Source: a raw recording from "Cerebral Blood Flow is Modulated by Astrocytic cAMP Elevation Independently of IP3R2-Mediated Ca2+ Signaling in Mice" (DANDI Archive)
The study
The authors ask whether a rise in cAMP in astrocytes, the cells that wrap the brain's blood vessels, changes vessel diameter, and whether this needs calcium release through the IP3 receptor type 2. In test mice, astrocytes carry bPAC, a bacterial enzyme that makes cAMP under blue light.

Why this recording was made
It is one of many, from the control group compared with bPAC mice, and was not chosen for what it shows. An awake 10-week-old male C57BL/6j mouse gets a 1 s blue-light pulse at 14.2 to 15.2 s; an even flash then is light leaking into the camera. Somatosensory cortex is seen from above by one-photon macroscope. Left: fluorescence of a red astrocyte calcium indicator (brighter when calcium rises); vessels are dark and single cells unresolved. Right: smoothed change from the first 14 s (mid-grey none, white brighter, black dimmer; -20% to +20%). Blood volume, movement and bleaching also alter brightness; neither motion nor bleaching was corrected. The clip is an excerpt, 0 to 89.4 s, 150 frames about 0.6 s apart, each averaging three raw frames. Scale not recorded; the view may be rotated or mirrored.

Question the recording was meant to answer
Without bPAC, does astrocyte calcium signal or vessel appearance change around the blue-light pulse, and if so when and where?

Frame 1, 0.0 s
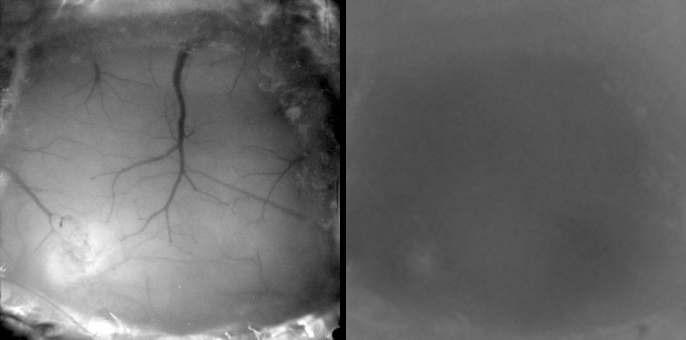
Astrocytes tile the cortex and wrap its vessels with endfeet, placing them between active neurons and the smooth muscle and pericytes that set vessel diameter. In other work, noradrenaline, released with arousal or movement, raises astrocyte calcium largely through Gq receptors and IP3 receptor type 2, often across wide areas at once; deleting that receptor strongly reduces the calcium rise at the start of locomotion (PMC12293227). Raised cAMP is a separate signal whose effects on calcium and vessel tone the study tests. This mouse lacks bPAC, so the blue pulse should make no cAMP; any response would have to come from the light itself, from arousal or from spontaneous activity.

Pial vessels branch over the cortex as dark trees because haemoglobin absorbs light and blood carries no indicator. The wide, dark, tapering trunk with its branches looks more like a vein, and the paler, more even vessel that crosses it more like an artery, but shape alone can't prove this. The pooled signal of many astrocytes fills the tissue between them, with a brighter patch near one edge that could be uneven expression or local tissue damage.

Fluorescence now sits about 7 to 8% below its own 14 s average across cortex and 2 to 6% below in the margins, diffusely and without vessel outlines. The clip starts well into the recording, so a start-up effect is unlikely; astrocyte calcium is probably low relative to an average that also contains whatever activity follows within those 14 s.

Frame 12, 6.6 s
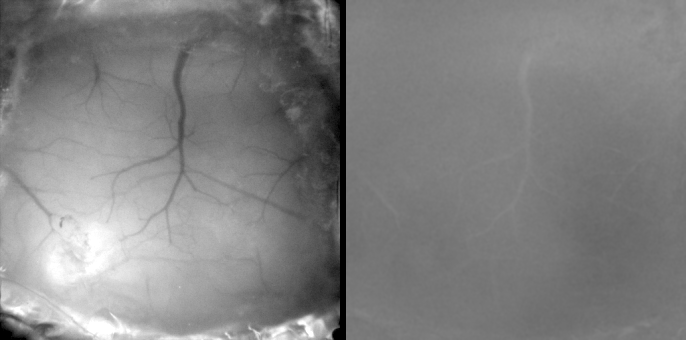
The cortex shifts state abruptly here, about 8 s before the blue pulse, so light cannot be the cause. Up to 5.4 s the pooled astrocyte signal stays below its average, with only a slow upward creep. By 6.6 s it has gained about 4 to 6% across the field to near average, least in the tissue to one side of the trunk. That spread would fit noradrenaline raising calcium in many astrocytes together during arousal, but the margins also brighten, so movement or changed illumination may contribute.

The trunk and several separate vessel trees of the same dark kind brighten more than the tissue around them: the trunk's contrast falls from about 12.3 to 11.4%, while the paler vessel crossing it holds at 4.4%. Defocus or scattered light should fade both kinds, so less blood in veins is the likelier reading, although the brain also shifts sideways very slightly at 6.0 s. In other mice, large draining veins lose haemoglobin at the start of locomotion, before arteries fill (PMC11931294). The trunk's width does not measurably change, so I can't call it constriction.

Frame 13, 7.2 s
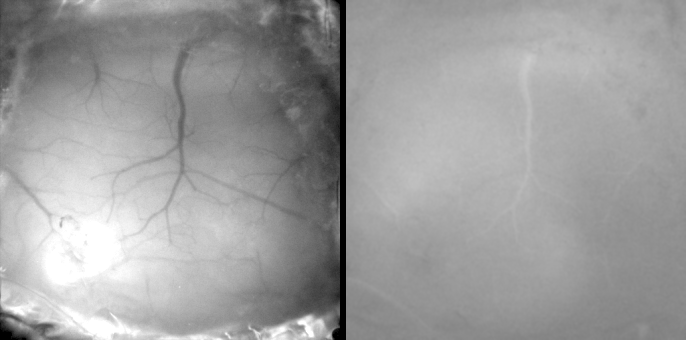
Astrocytes across the cortex are probably now in a fast, shared calcium rise, still 7 s before the blue pulse. In one 0.6 s step their pooled signal climbs from near its average to roughly 4 to 9% above it. The rise is uneven: it is strongest in a broad, soft-edged territory on the bright-patch side of the trunk and weaker across the trunk. A lamp change should raise all tissue by a similar fraction, so this regional pattern favours noradrenaline-driven calcium release during arousal, though arousal is not measured here. The margins brighten too, so movement or scattered light may still add to it.

The two kinds of vessel now move in opposite directions. The trunk reaches its palest, about 11% contrast, while the paler arching vessel and its continuation across the trunk begin to darken, from 4.4 to 4.8%. Neither brighter tissue nor defocus should do both at once. An artery starting to take on blood while a vein is still emptied would, although vessel type is inferred and neither width changes measurably.

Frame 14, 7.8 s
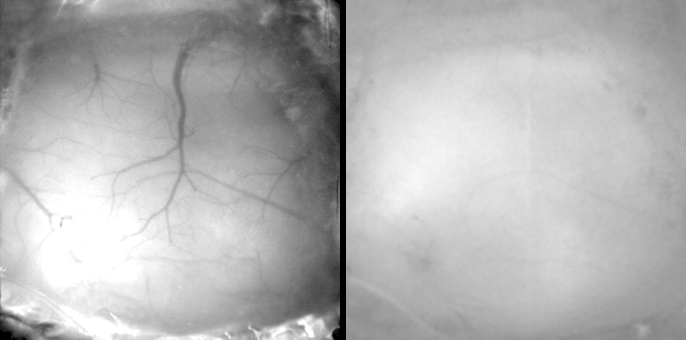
Astrocytes across the exposed cortex are still loading calcium together, at a steady pace: another 6 to 8% in 0.6 s brings the pooled signal to about 12 to 17% above average. The same territory beside the trunk stays highest, but tissue across the trunk is rising almost as fast, so the cells are following a shared drive with regional differences in size. The margins rise less than the cortex, which makes a lamp change less likely and fits noradrenaline acting on many astrocytes at once, though arousal remains a guess. Blue light is still more than 6 s away.

The arching vessel and its continuation across the trunk are now clearly darker, their contrast up by about a fifth or more from 5.4 s, and a second pale vessel below the trunk darkens with them, while the trunk is still slightly pale. Tissue fluorescence catching up cannot darken one kind and pale the other, so early arterial filling, probably by dilation, fits best. No width change is measurable, so calibre itself is not shown.

The brightest patch rises least at its core. Its whited-out look is only the display's limit; extra steady fluorescence there would make the same calcium rise a smaller fraction.

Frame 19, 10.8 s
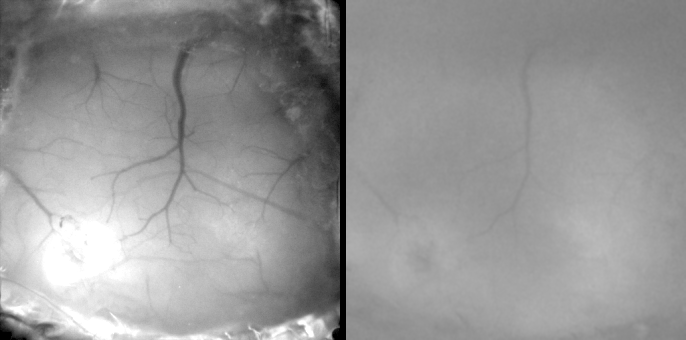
Astrocytes have completed most of a shared calcium transient before any blue light arrives. Their pooled signal peaks at 8.4 to 9.0 s, just above 20% in the leading territory beside the trunk and at 18 to 19% across it, then falls steeply after 9.6 s to about 4 to 7% above average. Pumps clearing calcium into stores and out of the cells would produce this fall, but it is quick for astrocytes, so absorption by extra blood may hasten it. The territory that led is now dimmer than tissue across the trunk, which a simple lamp change would not explain.

From 9.0 to 9.6 s the trunk and its branches darken relative to tissue, and by 10.8 s the trunk's contrast reaches 14%, against about 12% before the event, consistent with more blood in it. The arching vessel and its continuation darkened first, and the continuation stays dark until 10.2 s before easing to 4.8%, still above its 4.4% start; neither thins measurably. One reading is an artery that took on blood early and a crossing vein that filled 2 to 3 s later. Vessel type is inferred, but a focus shift should not give the two kinds different timing.

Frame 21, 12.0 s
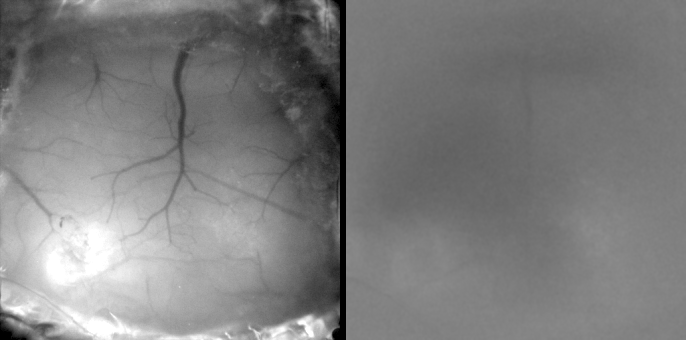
Astrocyte calcium is still returning from the shared transient, about 2 s before the blue light. The pooled signal falls steadily through 11.4 s, from a few percent above average to between average and 4% below. The territory that led the rise goes lowest, so the cells that responded most strongly may also be clearing calcium soonest. This is not an undershoot: the average includes the transient itself, and tissue sat 5 to 8% below it beforehand. Extra blood in the capillary bed could deepen the soft-edged dim territory.

The trunk's dark outline fades and its branches nearly vanish from the change map. The trunk's contrast eases from 14 to 13%, still above its level before the event, so the probable vein is draining but has not finished. Its width does not change measurably.

As the signal falls, the brightest patch loses much of its whited-out area, which marks the display's limit, and its core is now the least dimmed tissue. A smaller fractional rise and a slower fall there fit extra steady fluorescence, with local tissue differences possible.

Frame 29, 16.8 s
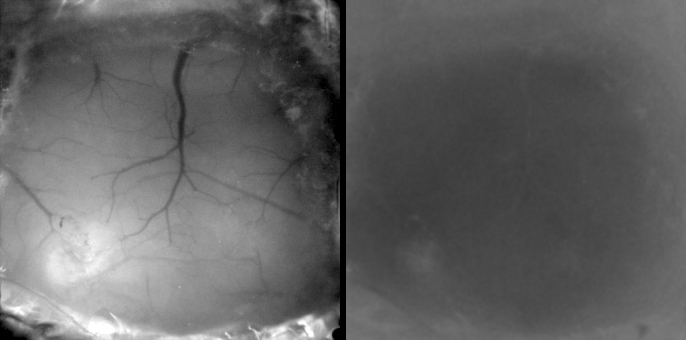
Astrocyte calcium keeps settling until just before the pulse, and the cells show no clear response in the first 1.6 s after it. Their pooled signal falls to about 7 to 9% below average by 13.8 s, near its level before the transient. Tissue across the trunk largely catches up with the territory that led, so that territory both rose a little more and left its peak sooner.

The jump at 14.4 and 15.0 s is light leak: it is larger in dim margins and reflective edge tissue than in cortex, and is gone by 15.6 s. It hides any calcium change during the pulse itself. Afterwards the cortex is about as dim as at 13.8 s, or very slightly dimmer, as expected without bPAC, though slower responses remain possible.

The trunk and its main branches do change just after the light: at 15.6 to 16.2 s the trunk's contrast is about 5% weaker than at 13.8 s (11.6 against 12.2%), recovering by 17 s or so. The paler crossing vessel shows no matching darkening, so this is not the arterial dilation that strong blue light causes in naive mice (PMC5290324). A small movement, a startle that briefly empties veins, or the tail of the earlier transient are likelier; no width change is measurable.

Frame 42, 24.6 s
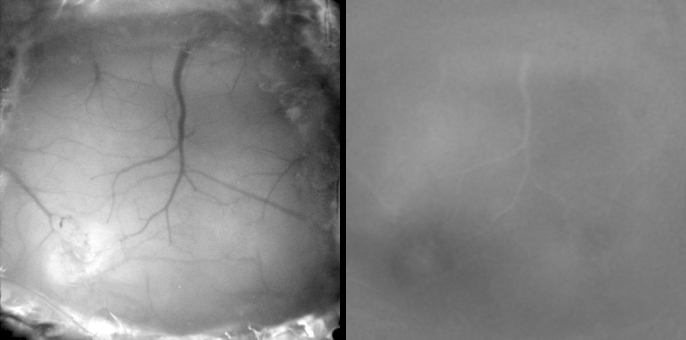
Astrocytes are starting a second shared calcium rise, about 8 s after the pulse. Until 21.6 s they stay quiet, their pooled signal sinking to about 11 to 13% below average, a few percent lower than before the first event, through further calcium clearance, bleaching or a little more blood. From 22.2 s the whole cortex brightens, and by 24.6 s much of it is near or slightly above average.

The order repeats the pre-light event: the trunk, its branches and the other dark trees brighten relative to tissue first, from about 22.8 s, then a soft territory on the bright-patch side of the trunk leads. By 24.6 s the paler crossing vessel is already darkening while the trunk is still pale, again as before. Recurrence about 17 s after the first onset favours spontaneous arousal, probably with noradrenaline release, over a response to light, though one trial can't exclude a delayed effect. The margins brighten less, and the brain shifts sideways very slightly around 24.0 s, so movement may contribute; no width change is clear.

Tissue at and beside the bright patch lags in percentage terms. Extra steady fluorescence could cause this without weaker calcium signalling.

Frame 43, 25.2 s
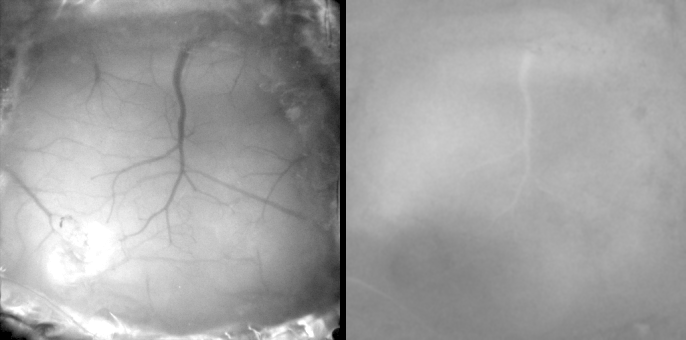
Astrocytes across the cortex are speeding up their second shared calcium rise, 10 s after the pulse ended. In one 0.6 s step their pooled signal climbs from near average to roughly 6 to 10% above it, again highest in the soft territory on the bright-patch side of the trunk. This closely matches 7.2 s, before any light, which favours a recurring internal drive, probably noradrenaline during arousal, over a blue-light effect. The margins near the trunk's base now brighten almost as much as cortex, however, so scattered light or movement may add to the rise.

The trunk, its side branch and the small separate trees all stay pale, the trunk at about 11% contrast, while the arching vessel and its continuation remain darker than at the start of the rise. A vein still low in blood beside an artery already filling fits this better than one uniform change in blood volume or focus. No width change is visible, so this isn't evidence of constriction.

Tissue around the bright patch gains almost as much in this step as the leading territory, and only its core gains less. Steady background fluorescence can explain that without damaged, less responsive astrocytes.

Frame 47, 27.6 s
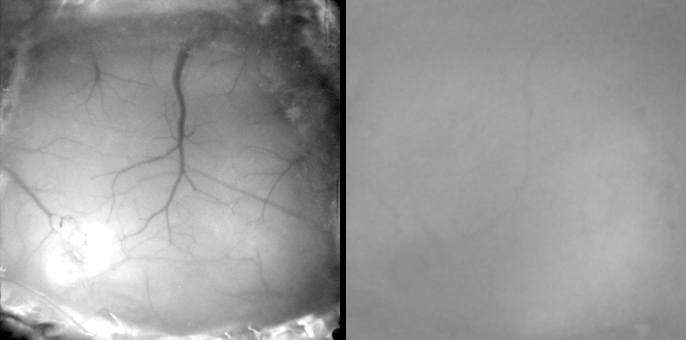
Astrocytes across the cortex have passed the peak of their second shared calcium rise and are clearing calcium. The leading territory peaks at 25.8 s, about 12% above average, then drops most steeply after 27.0 s to roughly 5%. Measured from its own low point, this rise is about 25%, close to the 27% before light, so the pulse did not visibly enhance it. Tissue across the trunk reaches its high level at about the same time but holds it until 27.0 s and is now the brighter, so the regions differ in how soon they let go. Tissue around the bright patch rises about 20%, much like tissue across the trunk; only the core rises clearly less.

The vessels also repeat their earlier order. The arching vessel and its continuation are already dark by 24.6 s, darkest at 26.4 s, and ease from 27.6 s. The trunk loses its pale outline after 25.8 s and is dark from 26.4 s. Recurrence strengthens the idea of early arterial filling followed by venous filling, probably tied to arousal. Vessel identity is unproven, but movement of the whole brain should not affect the two kinds about 2 s apart.

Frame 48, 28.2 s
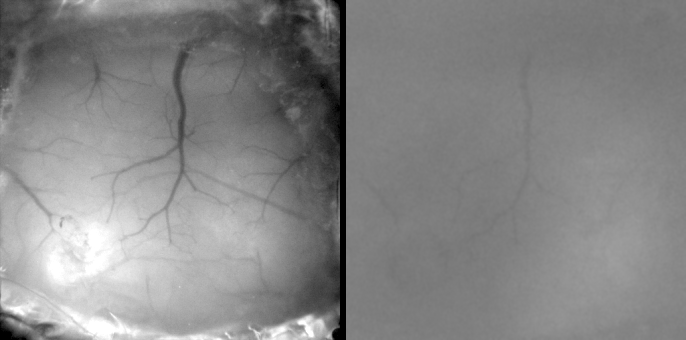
Astrocytes are now in the steepest part of their calcium clearance, about 13 s after the pulse. In one 0.6 s step the pooled signal loses about 4 to 5%, leaving the territory that led near its average and tissue across the trunk still a few percent above it. That keeps the earlier difference in timing. Calcium pumps probably drive the fall, but it is fast for astrocytes and the margins dim too, so extra blood or movement likely adds to it.

The trunk darkens further relative to tissue, and now its side branches and, faintly, separate trees on both sides do as well. Falling tissue fluorescence alone should leave the vessels lagging and relatively bright, so this favours more blood in them, as after the first transient. The arching branch and its continuation do not join in, which supports a different vessel type, probably arterial against venous. No calibre change is clear, and a focus shift remains possible.

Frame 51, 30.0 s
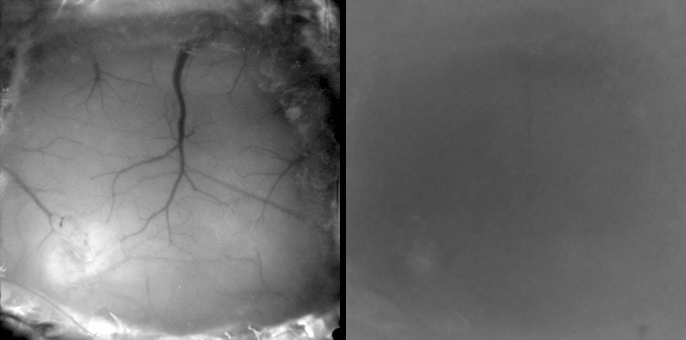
Astrocytes across the cortex have cleared most of the calcium from their second shared transient, about 15 s after the pulse. Their pooled signal loses another 7 to 8% in 1.8 s, with the steps becoming smaller. The territory that led ends lowest, about 8% below average, while tissue across the trunk stays 2 to 3% higher, so the earlier regional difference persists into recovery. The margins dim about half as much as the cortex, making a lamp drift an unlikely main cause; calcium pumps, perhaps helped by extra capillary blood, fit better.

The dark vessel outlines fade as tissue dims, first in the branches and last in the trunk, whose contrast eases from 13.6 to 12.8%. The same fading followed the first transient. Blood draining from the probable vein explains it most simply, since contrast is measured against the tissue beside it; no width change is clear.

The bright patch's core dims least, as it also rose least, which fits a steady background fluorescence diluting its change. Nothing here suggests a separate effect of blue light.

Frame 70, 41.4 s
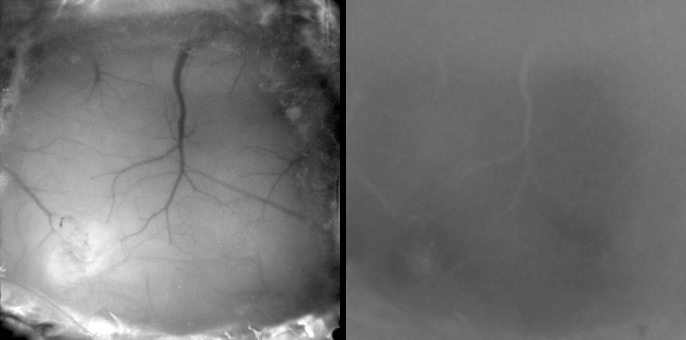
Astrocytes finish clearing calcium, rest for several seconds, then begin a third shared rise about 24 s after the pulse. Their pooled signal falls until 30.6 s, pauses for about 1 s, falls again to 33.6 s, then creeps to about 11 to 13% below average by 37.8 s. This is close to the low level before the second rise and about 4% below that before the first. A step after the first event followed by a near-flat floor is not what steady bleaching alone would give, so a lasting change in blood volume or in resting calcium may add to it.

By 39.6 s the trunk and its branches brighten relative to tissue, and by 41.4 s the same territory beside the trunk is highest, climbing to about 4 to 5% below average, while tissue across the trunk and around the bright patch stays a little lower. Onsets near 6, 23 and 39 s suggest a recurring internal drive, perhaps arousal with noradrenaline release, that the pulse neither started nor obviously reset; three onsets, the last a small one, can't establish a rhythm.

The margins brighten about half as much as the leading tissue, so movement or scattered light may contribute. The pale vessel across the trunk shows no darkening so far, unlike both larger events; no width change is clear.

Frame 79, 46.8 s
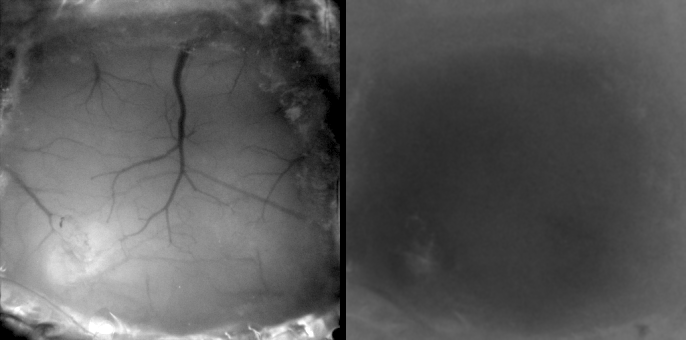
Astrocytes across the cortex cut their third rise short. Their pooled signal holds near 5 to 6% below average until 42.0 s, loses 3 to 5% by 43.2 s, recovers about 1% around 44.4 to 45.0 s, then slides to roughly 10 to 13% below average, close to its level before the rise. From low point to peak this event gained only about 8%, a third of the first two, so it supports a regular, repeating drive only weakly. A brief or weak arousal that released little noradrenaline could explain it. The fall is quick for calcium clearance, so blood absorption or movement may account for much of such a small change.

The territory that led the rise again ends lowest. The trunk loses its pale outline by 43.2 s, regains it faintly around 45.0 s and loses it again, without the clear darkening seen after both larger transients, and the pale crossing vessel does not darken at all. Any blood filling was therefore weaker or absent, consistent with a vascular response scaled to the size of the event. No width change is visible, and nothing points to the blue pulse.

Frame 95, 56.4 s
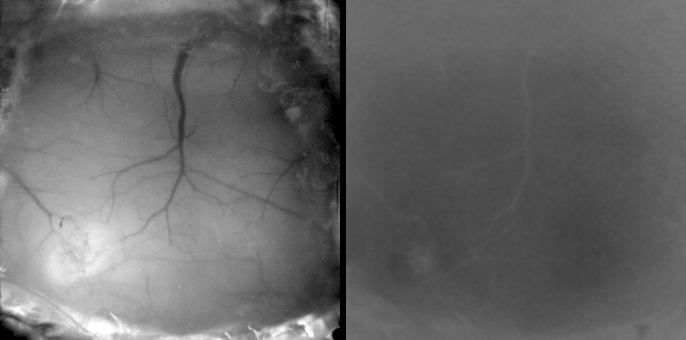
Astrocytes across the cortex stay mostly in a low-calcium state, with one small, shared lift. Their pooled signal wavers around 10 to 13% below average until 51.6 s, rises by about 4 to 6% to a brief peak 7 to 8% below average at 54.0 s, slips back to about 10% below by 55.8 s, and is climbing again at 56.4 s. The territory that led earlier rises slightly more than the dim lower region across the trunk. No large transient follows here, so this could be weak calcium release or less blood absorbing light; the margins brighten too, leaving room for movement or illumination.

The trunk and its branches brighten faintly relative to tissue around 48.0 to 49.8 s, clearly at 53.4 to 54.0 s and again at 56.4 s. Between the last two the outline fades at 54.6 s and the trunk is briefly slightly dark at 55.2 s, a small version of the paling and refilling seen with larger events. A very small sideways shift of the brain at 55.8 s shows that movement accompanies it. Brief changes in venous blood fit the sequence better than sustained constriction; no width change is clear.

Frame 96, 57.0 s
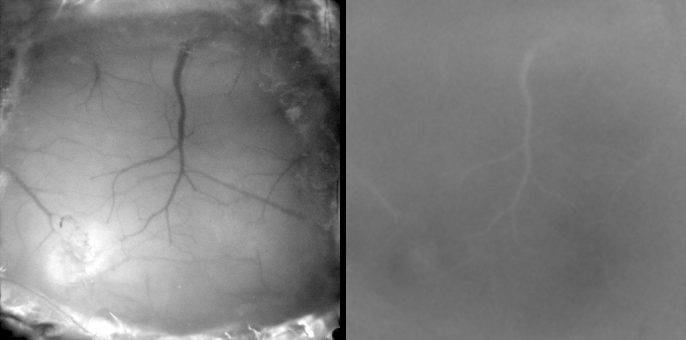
Astrocytes across the cortex are probably beginning another shared calcium rise, about 42 s after the pulse. From 8% below average, their pooled signal gains about 4 to 6% in 0.6 s, much like the abrupt first step at 6.6 s. The larger onsets so far, near 6, 23, 39 and now 57 s, are 16 to 18 s apart, but a smaller lift at 53 s came between, so this is not a clean rhythm. Arousal with noradrenaline release remains the likeliest source; nothing ties it to the blue light.

The territory beside the trunk gains most, but only slightly, and tissue around the bright patch keeps pace this time. The margins gain about two thirds as much as cortex, so part of the step may not be calcium.

The trunk, most strongly near its base, its branches and the separate dark trees on both sides brighten beyond tissue; the trunk's contrast drops to 11%, as at 7.2 s. The paler crossing vessel darkens slightly instead, which argues against simple defocus and for a brief loss of venous blood while an artery begins to fill. No width change is visible, so it isn't evidence of constriction.

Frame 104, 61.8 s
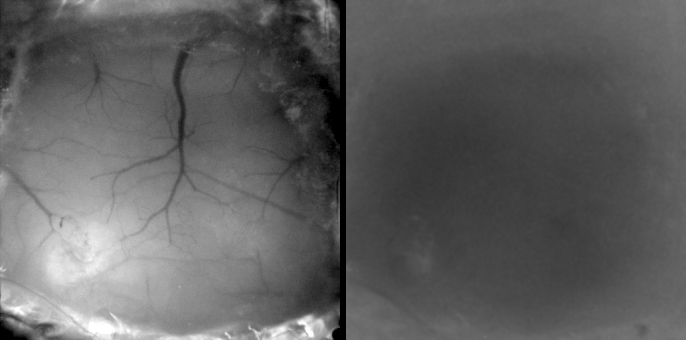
Astrocytes across the cortex complete a short fourth calcium transient and return to their low resting state, about 47 s after the pulse. Their pooled signal peaks around 57.6 to 58.8 s, about 2% above average in the territory beside the trunk, which is again highest. It eases to about 2 to 3% below by 60.0 s, then drops 5 to 7% by 61.2 s and reaches about 9 to 11% below. That territory again ends lowest and the margins dim less, so calcium clearance probably contributes. Such a fast late drop is unusual for pumps alone, so extra capillary blood or movement likely adds to it.

The trunk loses its pale outline by 58.2 s and darkens only slightly at 61.2 s, to 12.9% contrast against 14.0 and 13.6% after the first two transients. The arching vessel and its continuation also darken early but less, the continuation reaching 4.9% at 57.6 to 58.2 s against 5.3 to 5.4% then. Arterial and venous filling therefore both appear weaker in a smaller event, in the same order. No width change is clear, and nothing implicates the blue light.

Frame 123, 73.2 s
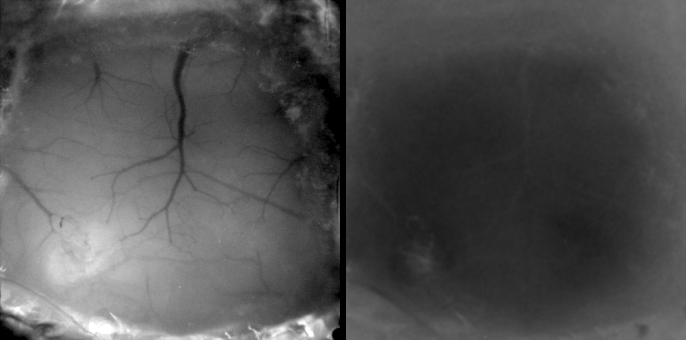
Astrocytes across the cortex sink back into their low-calcium state and fire no full transient, 47 to 58 s after the pulse. Their pooled signal falls from about 10% to 12 to 14% below average by 65.4 s, lifts by roughly 2.5 to 3.5% to a brief peak at 68.4 s, then drifts to about 13 to 15% below, deepest in the lower region across the trunk. The floor is only about 1% lower than around 47 to 51 s, which gradual bleaching could explain without ever-lower calcium.

The trunk, its branches and a tree near the bright patch grow paler than tissue from about 62 s and most at 67.2 s, as before earlier rises, but no territory takes over and the outlines fade. No clear trunk darkening follows. The paling can therefore occur without a large astrocyte transient. The margins brighten too at 67.2 s, so a small brain movement or illumination change, or a brief fall in venous blood, remains possible. By 69.6 s the pale vessel across the trunk is also slightly paler than usual, so it took on no extra blood in this small event. No width change is clear, and nothing points to a late blue-light effect.

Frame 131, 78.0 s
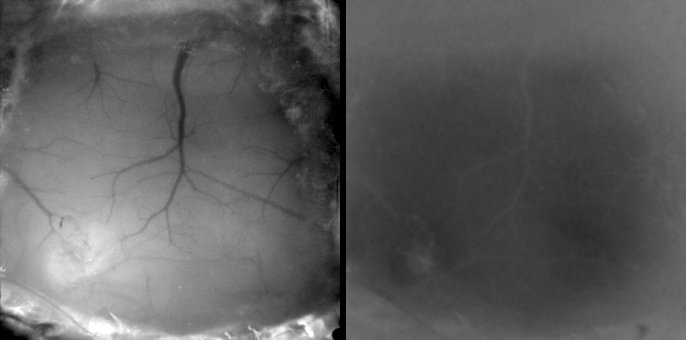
Astrocytes across the cortex stay at their low-calcium floor for most of this interval, then may be starting another shared rise, about 63 s after the pulse. Their pooled signal holds near 13 to 15% below average until about 75 s and creeps up by roughly 1% to 77.4 s. It then gains about 1 to 2% in the next 0.6 s, to around 10 to 12% below.

The trunk, its side branches and the separate dark trees brighten beyond tissue in that same step, as before the earlier rises. The step at 67.2 s looked similar and died out, however, so this may fail too. No territory clearly leads, and the margins brighten nearly as much as cortex, so a small brain movement, scattered light or a brief fall in venous blood could explain most of it. The paler arching vessel and its continuation do not change.

No full transient appeared near 73 to 75 s, where the 16 to 18 s spacing of the earlier onsets would have placed one. Irregular arousal therefore fits better than a steady rhythm. No width change is clear, and the delay gives no reason to implicate blue light.

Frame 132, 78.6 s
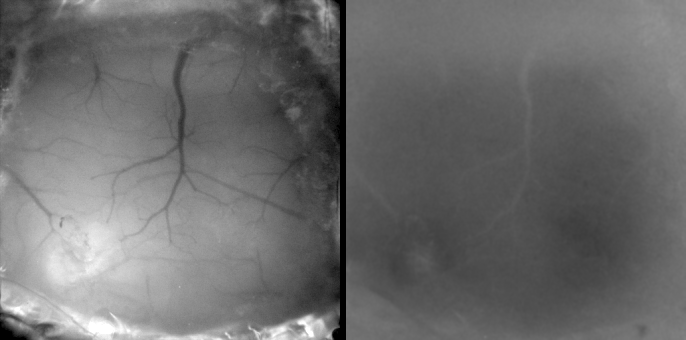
Astrocytes across the cortex carry their shared rise into a second step, about 63 s after the pulse, so it has already outgrown the 2.5 to 3.5% lift that died out after 68.4 s. Their pooled signal gains roughly another 3 to 4% in 0.6 s, to about 6 to 7% below average in the territory on the bright-patch side of the trunk. That territory is beginning to lead, as in earlier events, while the lower region across the trunk and tissue around the bright patch lag. This regional order favours real calcium release, probably driven by noradrenaline during arousal, but the margins brighten nearly as much, so movement or scattered light still contributes.

The trunk brightens further relative to tissue, most strongly near its base, to about 11% contrast, the level it reached at the start of each earlier rise. Its side branch and the small separate trees keep the paling they already had. The pale crossing vessel is steady, so a general loss of focus is a poor explanation; a brief loss of blood from the larger vein fits better. No width change large enough to trust is visible, so constriction remains unproven.

